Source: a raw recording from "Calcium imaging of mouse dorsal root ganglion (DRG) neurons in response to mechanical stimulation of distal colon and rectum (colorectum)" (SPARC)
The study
Mouse colorectum, spinal nerves and attached T12 to S1 ganglia are kept ex vivo in 32–34°C Krebs solution. The colorectum is distended, sheared by fluid flow or exposed to chemicals while whole ganglia are filmed, to find which neurons respond and where they lie.

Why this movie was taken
One of many recordings across mice, ganglia and stimuli, collected to survey colorectal sensory neurons; not chosen for its content. L6 ganglion, male, 20 weeks, zymosan group. VGLUT2 neurons express GCaMP6f (brighter when calcium rises); only a small share serve the colon. The stimulus, read from the file name, is probably graded distension (15 to 60 mmHg); onset times are not recorded. Widefield, 175 frames over about 35 s (timing inferred from this mouse's other recordings), one frame kept in 12, so brief events can be missed. Scale unknown. Top: fluorescence as deposited, reduced. Bottom: same field aligned, each spot's rise over baseline relative to surroundings (black none, white 6%), lightly smoothed; it hides whole-field changes, and movement, focus shifts, debris or dust can light it up.

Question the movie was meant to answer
Do any neurons in this ganglion change their calcium signal during the recording, and if so, where and when?

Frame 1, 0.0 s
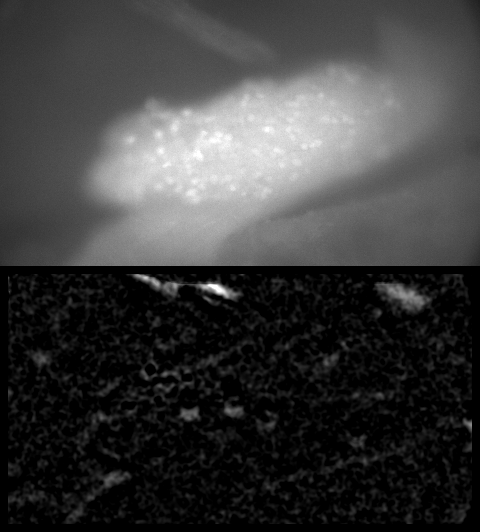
This L6 dorsal root ganglion holds the cell bodies of sensory neurons, crowded into a swelling that continues into paler nerve or root tissue at its ends. Each neuron is pseudounipolar: one branch of its axon runs to a peripheral target, the other to the spinal cord. A small minority innervate the colorectum through the pelvic nerve; in tracing work about 3% of VGLUT2 neurons in these ganglia do (PMC6513768). When the gut wall is stretched, mechanically gated channels in their endings depolarize the membrane, and spikes travel along the axon past the ganglion. Spikes that invade the soma open voltage-gated calcium channels, and GCaMP6f brightens. Graded distension, the probable stimulus, would test which somata are recruited; zymosan treatment, in other work, can sensitize such afferents.

At this moment the ganglion looks largely quiet. Dozens of somata stand out over a diffuse glow, but that brightness probably reflects indicator level, resting calcium and depth, not firing. Two or three patches over the central neurons sit slightly above baseline, but each is about three times wider than a soma, so shadows on the optics lying out of register with the tissue explain them better than calcium. The strongest apparent rises lie outside the cell-body region, along a loose strand and the tissue beyond one end, so movement explains them better than neuronal activity.

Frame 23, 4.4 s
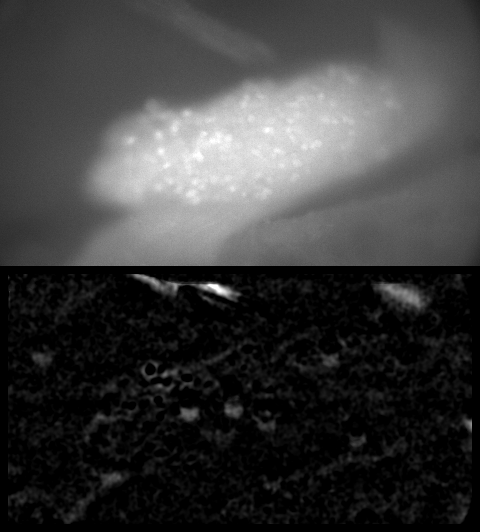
One neuron in the middle of the ganglion fired, or at least shows brief calcium rises of the kind firing produces. A compact, soma-sized spot is absent at the start, jumps by about 5% at 0.8 s, begins to fall, rises again at 1.6 s to about 6%, stays strong through 2.2 s, fades from there and is essentially gone by 4.4 s. Fast steps and slower decays, in place while its neighbours hold steady and the tissue does not move, fit spikes opening calcium channels in the soma, followed by clearance through pumps, exchangers and internal stores. Two steps 0.8 s apart mean at least two spikes or short bursts; in the same kind of preparation single spikes give separable transients at 1 Hz (PMC6513768), but spike number cannot be read from these sparse samples.

Whether this cell serves the colon is open: onset of distension is unknown, and DRG neurons can also fire spontaneously.

The faint central patches noted earlier barely change, as do the strand and outer tissue, so shadow and baseline offset still explain them better than activity. No other soma shows a clear transient, so there is no sign of broad recruitment.

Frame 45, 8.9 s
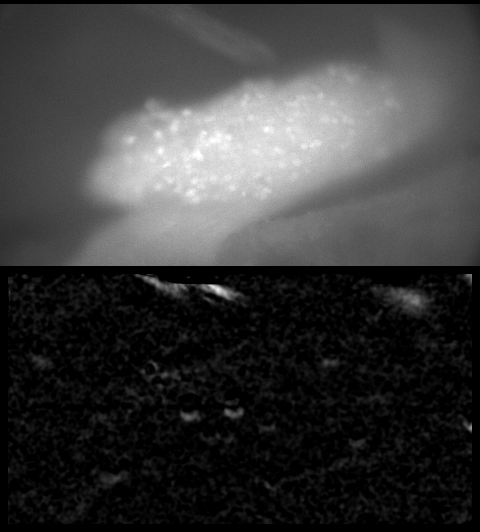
The same central neuron shows another brief calcium rise: the spot returns to the same place, jumping by about 4% at 5.4 s after only a faint remnant at 4.4 and 5.2 s. It holds to 5.6 s, is dimmer at 6.6 s, faint by 7.4 s and lost in the background by 8.9 s. Rapid rise and slower fall again fit calcium entry during spikes followed by clearance. This rise has a single step and is shorter than the first, so probably fewer spikes invaded the soma. No other soma shows a comparable transient.

From about 6.0 s the whole preparation is also pulled slowly aside, by somewhat less than a soma diameter, reaching a held position near 8.4 s. Distension tugging on the attached nerve could do this, as could bath flow. If this is a distension step, the neuron fired about half a second before the tissue visibly moved, and its earlier transient came well before any pull, which points to intermittent or spontaneous firing more than to a response; without a pressure record that stays open.

The central patches thin into crescents as the tissue slides beneath them, as shadows fixed in the optics would.

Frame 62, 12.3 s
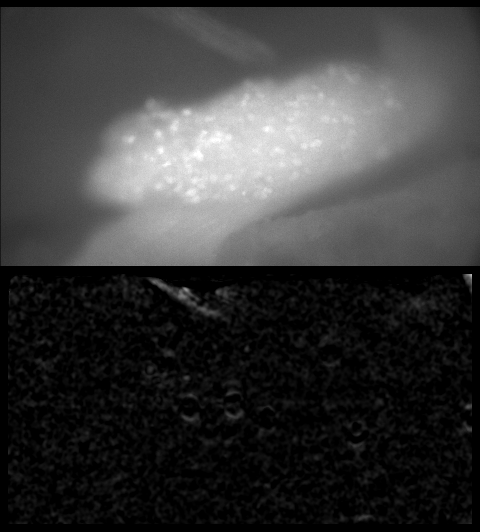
No neuron shows a new calcium transient over this interval, so the cell that was active earlier appears silent again. Calcium entry large enough to lift GCaMP6f above background is absent or too brief to catch, although a few spikes could go undetected.

The preparation itself relaxes and is then pulled again. The small displacement that began near 6.0 s is held to about 10.3 s and partly reverses by 11.1 s. From about 11.9 s the ganglion is carried the same way, quickly passing its earlier position by 12.3 s. In that step the shadow crescents turn into fainter rings, and the bright patches on the loose strand and outer tissue change shape or fade. Calcium clearance in separate cells would not be so synchronous.

A pull of four to five seconds, a short release and a second, larger pull would suit successive distension steps tugging on the attached nerve; bath flow or gut contraction could also move the ganglion. No recruitment accompanies either movement so far.

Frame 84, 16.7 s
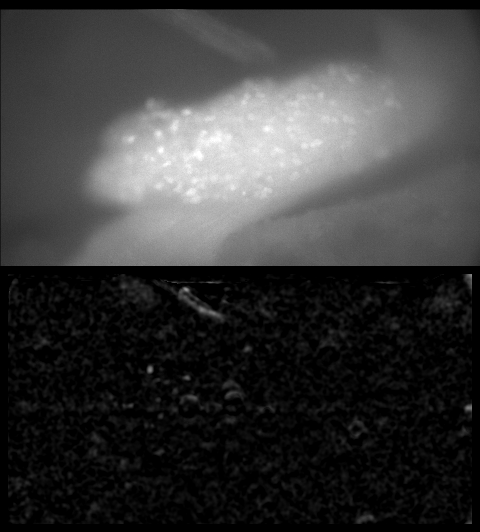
The ganglion is held in a second, larger displacement, about twice the first, and several somata seem to brighten with it, most clearly one on the free margin. Only a faint ring marks this cell at 12.3 s; a compact spot is there by 13.1 s, is stronger by 13.7 s and holds to 16.7 s without clear decay. A slowly adapting stretch-sensitive afferent firing throughout a held distension could do this, with calcium entry balancing clearance.

Movement is the better explanation, though. The rise grows step by step as the preparation shifts and settles, other bright cells near the margin strengthen more weakly on the same course, and the somata across the ganglion become slightly sharper, as a small tilt or refocusing would make them. The shadow rings become arcs and the strand's bright patch narrows together with them. The earlier transients decayed in place at their own pace, so they remain firmer evidence of firing.

The previously active central cell shows no new transient, and there is no broad recruitment. A decline at this margin while the tissue stays still would favour calcium.

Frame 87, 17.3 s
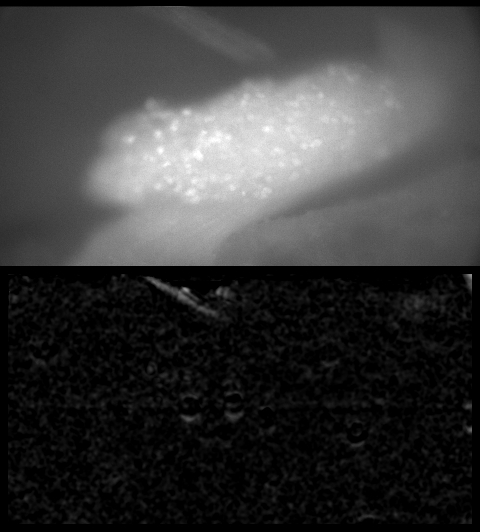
The marginal soma loses its apparent calcium rise as the second displacement relaxes, so its sustained signal now looks much more like displacement or a focus change than firing. Its spot is strong at 16.7 s, weaker by 16.9 s and reduced by 17.3 s to the faint ring seen as this displacement began. The fainter spots over its neighbours fade with it, while the dust arcs swap sides and the bright edge of the loose strand lengthens. A tilt or refocusing of the tissue would couple all of these. Calcium clearance should not, and the central neuron's earlier transients took a second or more to fade, against roughly half a second here.

Calcium is not excluded: if distension ended, an afferent could fall silent just as the pull on its nerve relaxed, but no pressure record tests this. No other soma brightens, and the central neuron stays quiet.

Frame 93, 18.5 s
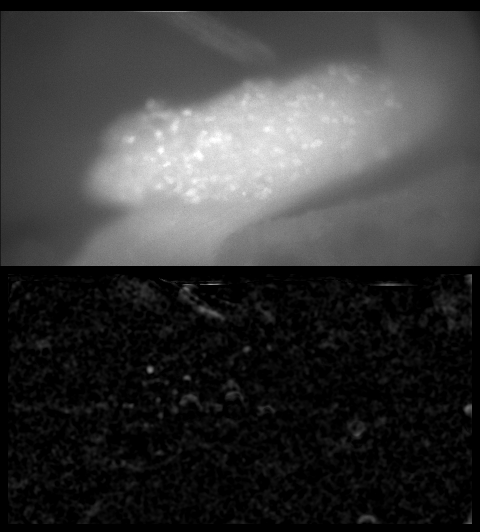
The ganglion is being displaced again, and the marginal soma's apparent calcium rise returns with it, so that signal looks even less like firing. From 17.3 to 18.1 s the tissue stays still and the cell shows only its faint ring. By 18.3 s a weak spot forms as the preparation starts to shift, and by 18.5 s, after a larger shift, it is compact and bright. In the same step the dust arcs swap sides again and weaker spots appear over other bright cells, several near the same margin. One tilt or focus change would brighten them all together, whereas independent afferents would be unlikely to keep pace with the tissue's position twice.

If each pull on the nerve reflects a distension step, a stretch-sensitive afferent could also fire in time with it; only a rise or decay while the tissue stays still would separate the two. The central neuron with the earlier transients remains quiet, and no broad recruitment is evident.

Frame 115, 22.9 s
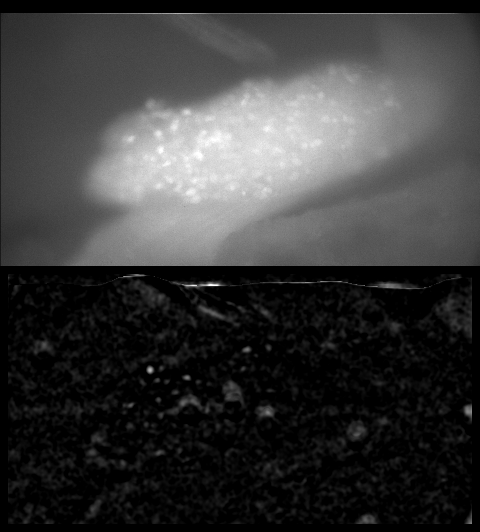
The central neuron fires again: the compact spot returns at the same place as in its two earlier active periods. Only a faint arc lies there at 18.5 s. The soma brightens from 19.3 s, holds to 19.9 s, dips at 20.1 to 20.7 s, rises again at 20.9 s to its peak near 21.1 s and fades through 22.9 s. The second rise begins while the tissue and neighbouring spots hold still, and the fall also runs against their plateau, which favours calcium entry and clearance. The first rise is less certain because it coincides with a small further shift. The broader patch left at 22.9 s is probably displacement against an optical shadow, like the nearby arcs. Two separate rises suit intermittent firing, but sparse sampling cannot count spikes.

The marginal soma and several weaker spots strengthen together by 19.3 s, then stay nearly constant. That shared plateau follows the tissue's new position, so displacement remains the better explanation for them. The central neuron fires within this held displacement but showed nothing in the previous one, so a response to stretch would have to be inconsistent or need a stronger stimulus. Broad recruitment is still not evident.

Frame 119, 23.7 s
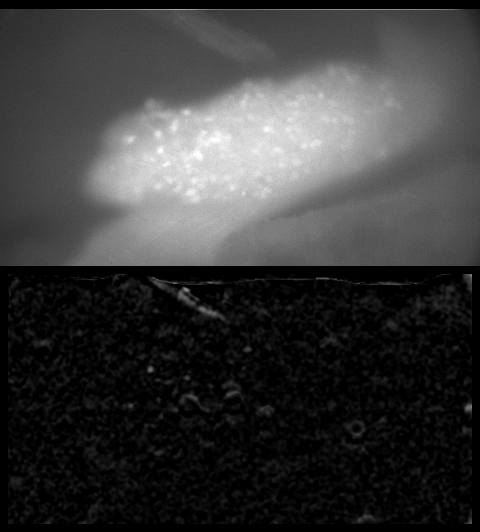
The ganglion is moving back toward its earlier position, and the apparent calcium rises fade with it, so this looks like mechanical relaxation of the preparation, not a group of neurons falling silent. The marginal soma and the weaker spots hold steady to 23.1 s, begin to dim at 23.3 s as the tissue starts to shift, and are mostly faint by 23.7 s. Over the same steps the patches over the optical shadows thin to arcs and the bright edge of the loose strand lengthens. This is the second time the marginal cell has lost its signal during a return movement. Separate somata clearing calcium would be expected to decay at their own rates.

Release of distension could slacken the nerve, as could a spontaneous contraction of the gut wall or bath flow; an afferent stopping at that moment remains possible.

The central neuron shows no new transient. The broad patch beside it collapses into arcs, which supports the earlier reading of displacement.

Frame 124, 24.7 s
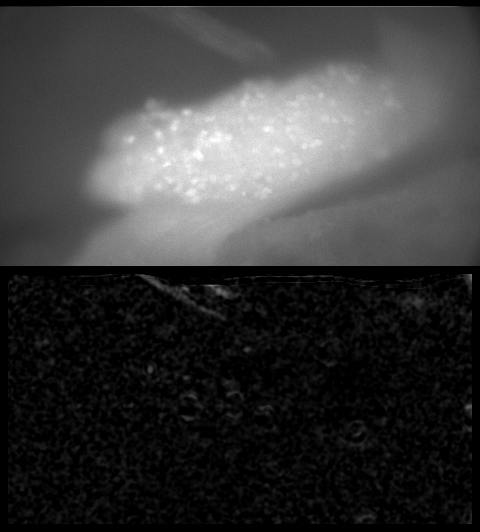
The ganglion finishes relaxing, pauses briefly, then starts to shift again, and no neuron shows a convincing calcium transient. The marginal soma loses its remaining signal by 24.1 s, shows only a faint ring at 24.3 and 24.5 s, and regains a weak, compact spot at 24.7 s, just as the tissue moves. A fainter spot nearby also fades and returns. This is the third time the marginal cell has brightened with a shift in this direction, so tilt or focus explains it better than firing, though an afferent driven by each pull is still possible.

The shifts now form a pattern: three held displacements of about four to five seconds, beginning near 6.0, 11.9 and 18.3 s, each larger than the last and followed by a brief return, and now the start of a fourth. Such evenly spaced, growing pulls are what graded distension would produce through the attached nerve; in a comparable preparation it was delivered as four 5 s steps from 15 to 60 mmHg (PMC6513768). Without a pressure record the link remains an inference.

The central neuron remains quiet, with only shadow arcs nearby, and the patch growing beside the loose strand lies outside the cell bodies.

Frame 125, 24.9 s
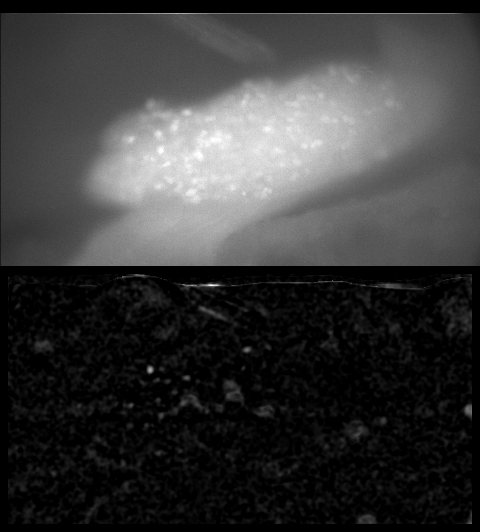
The ganglion is carried into its fourth and largest displacement so far, and a group of somata brightens with it in a single 0.2 s step, so this is probably tissue motion and not recruitment of afferents. The marginal cell goes from a weak spot to a strong one, the fainter cell farther along the margin follows, and about a dozen weaker spots appear where many of the brightest somata lie. GCaMP6f can rise this fast, so speed alone does not exclude firing. But only a small share of L6 neurons serve the colon, and so many neighbours switching on together, just as the tissue jumps, is better explained by tilt or refocusing. The shadow arcs thickening into patches and the strand's bright edge shortening in the same step fit that.

The central neuron shows no distinct compact core, only the broad patch seen during the previous displacement. A stretch-driven response could be hidden beneath the movement; cells that decay at their own rates once the tissue settles would reveal it.

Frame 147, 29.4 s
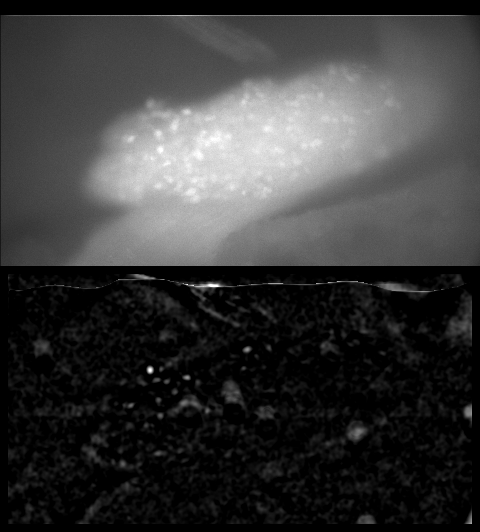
The ganglion is held in its fourth displaced position, and no neuron shows a distinct calcium transient. After small further shifts, by 25.1 s and again near 27.4 s, the tissue is nearly settled. The marginal soma, which strengthens with the shift, then stays bright through 29.4 s, and the weaker spots around it hold almost level too.

This is the test the last note asked for: if stretch had driven a burst in several afferents, their somata should have cleared calcium at different rates once the tissue stopped. None visibly does, so tilt or refocusing remains the better explanation for the group. A slowly adapting afferent could hold a plateau while the gut stays distended, so the marginal cell is not fully excluded, but a dozen neighbours doing so together is unlikely.

The central neuron shows only the broad patch seen in the previous displacement, without a compact core that rises and falls. If these displacements are distension steps, it stays silent through the largest of them so far, which argues against it being a distension-locked afferent. The patches that strengthen beyond the cell-body region are probably optical shadows and outer tissue out of register.

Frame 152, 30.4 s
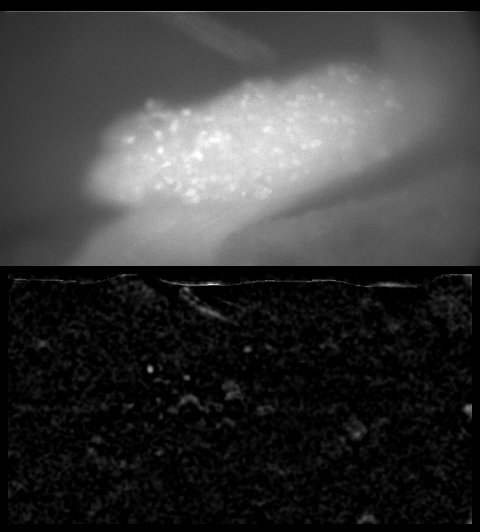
The ganglion begins to relax from its fourth displacement, and the apparent calcium rises fade with it, so the group again behaves like tissue following a pull and not like afferents ending a discharge. The marginal soma and its weaker neighbours hold nearly level to 29.8 s, start to dim at 30.0 s as the preparation shifts back, and decline together to 30.4 s, when most weak spots are lost and the marginal cell is reduced but still distinct. The shadow patches shrink in step, which neuronal calcium cannot explain.

The displacements are regular: they begin near 6.0, 11.9, 18.3 and 24.7 s, each lasts four to five seconds, and each is larger than the last, in rough proportion 4:9:13:15. That suits a programmed series of four distension steps of rising pressure tugging on the nerve better than handling or spontaneous gut contraction, although pressure was not recorded. An afferent firing through each step could be masked by this motion.

The central neuron shows no compact core, so no new transient is evident there.

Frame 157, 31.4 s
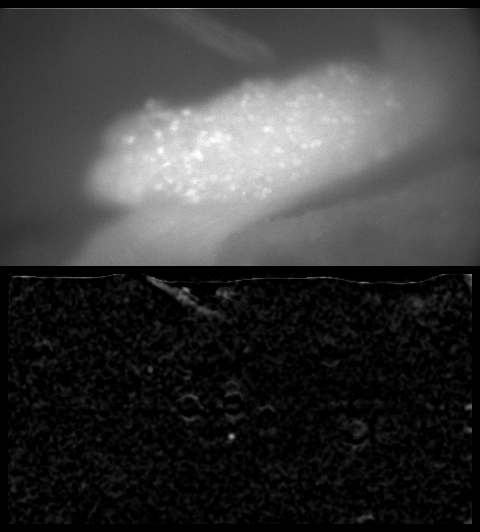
A second neuron in the middle of the ganglion is probably firing. A compact, soma-sized spot is absent through 30.8 s, appears at 31.0 s, and strengthens to 31.4 s. Its onset overlaps the end of the tissue's return, but the rise continues after the ganglion has nearly settled, and it runs opposite to the marginal soma and the weaker neighbours, which fade as before. No such spot appeared at the earlier returns, so calcium entry during spikes explains it better than tilt or focus.

This is not the intermittently active central neuron: with the tissue aligned, the cell lies about seven soma widths away, just outside the shadow rings, and the earlier neuron's own site stays dark. It begins about a second after the largest pull starts to relax, which could reflect a response to release of distension, or coincidence in a spontaneously firing cell; one event without a pressure record cannot decide. A slow decay in place would strengthen the case for calcium. No other soma joins it, so this looks like one cell, not recruitment.

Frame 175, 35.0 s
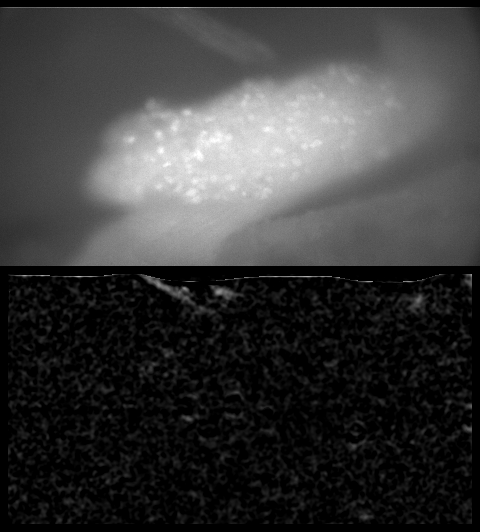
The second central neuron has very probably fired and is now clearing its calcium. Its compact spot, up about 4%, is bright at 31.4 s, dips at 32.0 s, recovers at 32.4 to 32.8 s, weakens through 33.2 s, is faint at 33.8 s and is lost by 34.4 s. The ganglion stays almost still throughout, so this decay in place supports entry through voltage-gated channels followed by pumping and buffering. The recovery probably reflects a second burst.

No other soma joins it, the marginal cell stays near baseline, and the first central neuron is silent. Across the recording that first neuron fired before any displacement, again just before the first one, and during the third, but not in the second or the fourth and largest. That loose relation favours intermittent spontaneous firing over a stretch-locked response. The second neuron fired only after the last release, a single event that could be an off-response or chance. Without pressure data a colonic origin remains open for both.

No fifth displacement follows. Four pulls of growing size and then none fit a completed four-step distension series.

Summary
This L6 ganglion holds pseudounipolar sensory somata; spikes from peripheral endings can invade them, open voltage-gated calcium channels and brighten GCaMP6f. Most somata stayed quiet for 35 s. Two neurons in the middle of the ganglion, about seven soma widths apart, very probably fired. The first rose by 5–6% at 0.8 and 1.6 s and decayed by 4.4 s, rose again at 5.4 s, and again at 19.3 and 20.9 s, always in the same place. The second rose by about 4% at 31.0 s, with another rise near 32.4 s, and cleared by 34.4 s in nearly still tissue.

The preparation was also displaced four times, from about 6.0, 11.9, 18.3 and 24.7 s, held four to five seconds each time and moved further each time. A marginal soma and, mainly in the later two, a dozen or so neighbours brightened and faded in proportion to these shifts while the whole ganglion sharpened. Tilt or focus change explains that better than recruitment, although stretch-locked firing could be hidden beneath it. Four growing pulls match four rising distension steps; other distension recordings show similar timing and two shear recordings of this ganglion show no such shift, so distension is the likely cause, though pressure was not recorded.

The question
Yes, for at least two neurons. One central neuron changes its calcium at 0.8–4 s, 5.4–7.4 s and 19.3–23 s; a second does so at 31.0–34 s. The first neuron's early events and the second neuron's event are the best evidence, because they decay at their own pace while neighbours do not; the 20.9 s rise also begins in still tissue. Whether other neurons respond is unresolved. The marginal soma is bright at 16.7, 22.9 and 29.4 s and absent at 0.0 and 35.0 s, but only while the tissue is displaced. Broad recruitment is not evident. Without pressure times, no event can be firmly assigned to distension or to a colonic afferent.

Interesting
The first neuron fires before any displacement and within only one of the four, so spontaneous activity is likelier than distension coding (fairly sure it is intermittent). Inflammation raises such firing in other ganglia (PMC11017743), but a zymosan link here is a guess. In a shear recording of the same focal plane neither neuron fired. Longer recordings without stimulus, in treated and control mice, with colonic retrograde label, would test it.

The second neuron fires once, about a second after the largest displacement starts to relax. It could signal the release of distension, or coincide by chance (doubtful, one event). Repeating the largest step and varying its length would show whether the firing follows the release.

The displacement and the marginal soma's signal grow together over all four pulls. The soma could encode stretch intensity, but tilt would scale the same way (sure of the trend, doubtful of a neural cause). A calcium-independent second fluorophore, synchronized pressure, and nerve block with lidocaine would separate them.

At 35.0 s the preparation remains offset from its 0.0 s position. Tissue may creep under load, and traction on the nerve could itself excite axons or somata (offset fairly sure, excitation speculative). Pulling the nerve without distending the gut, then anchoring the ganglion during distension, would test this.

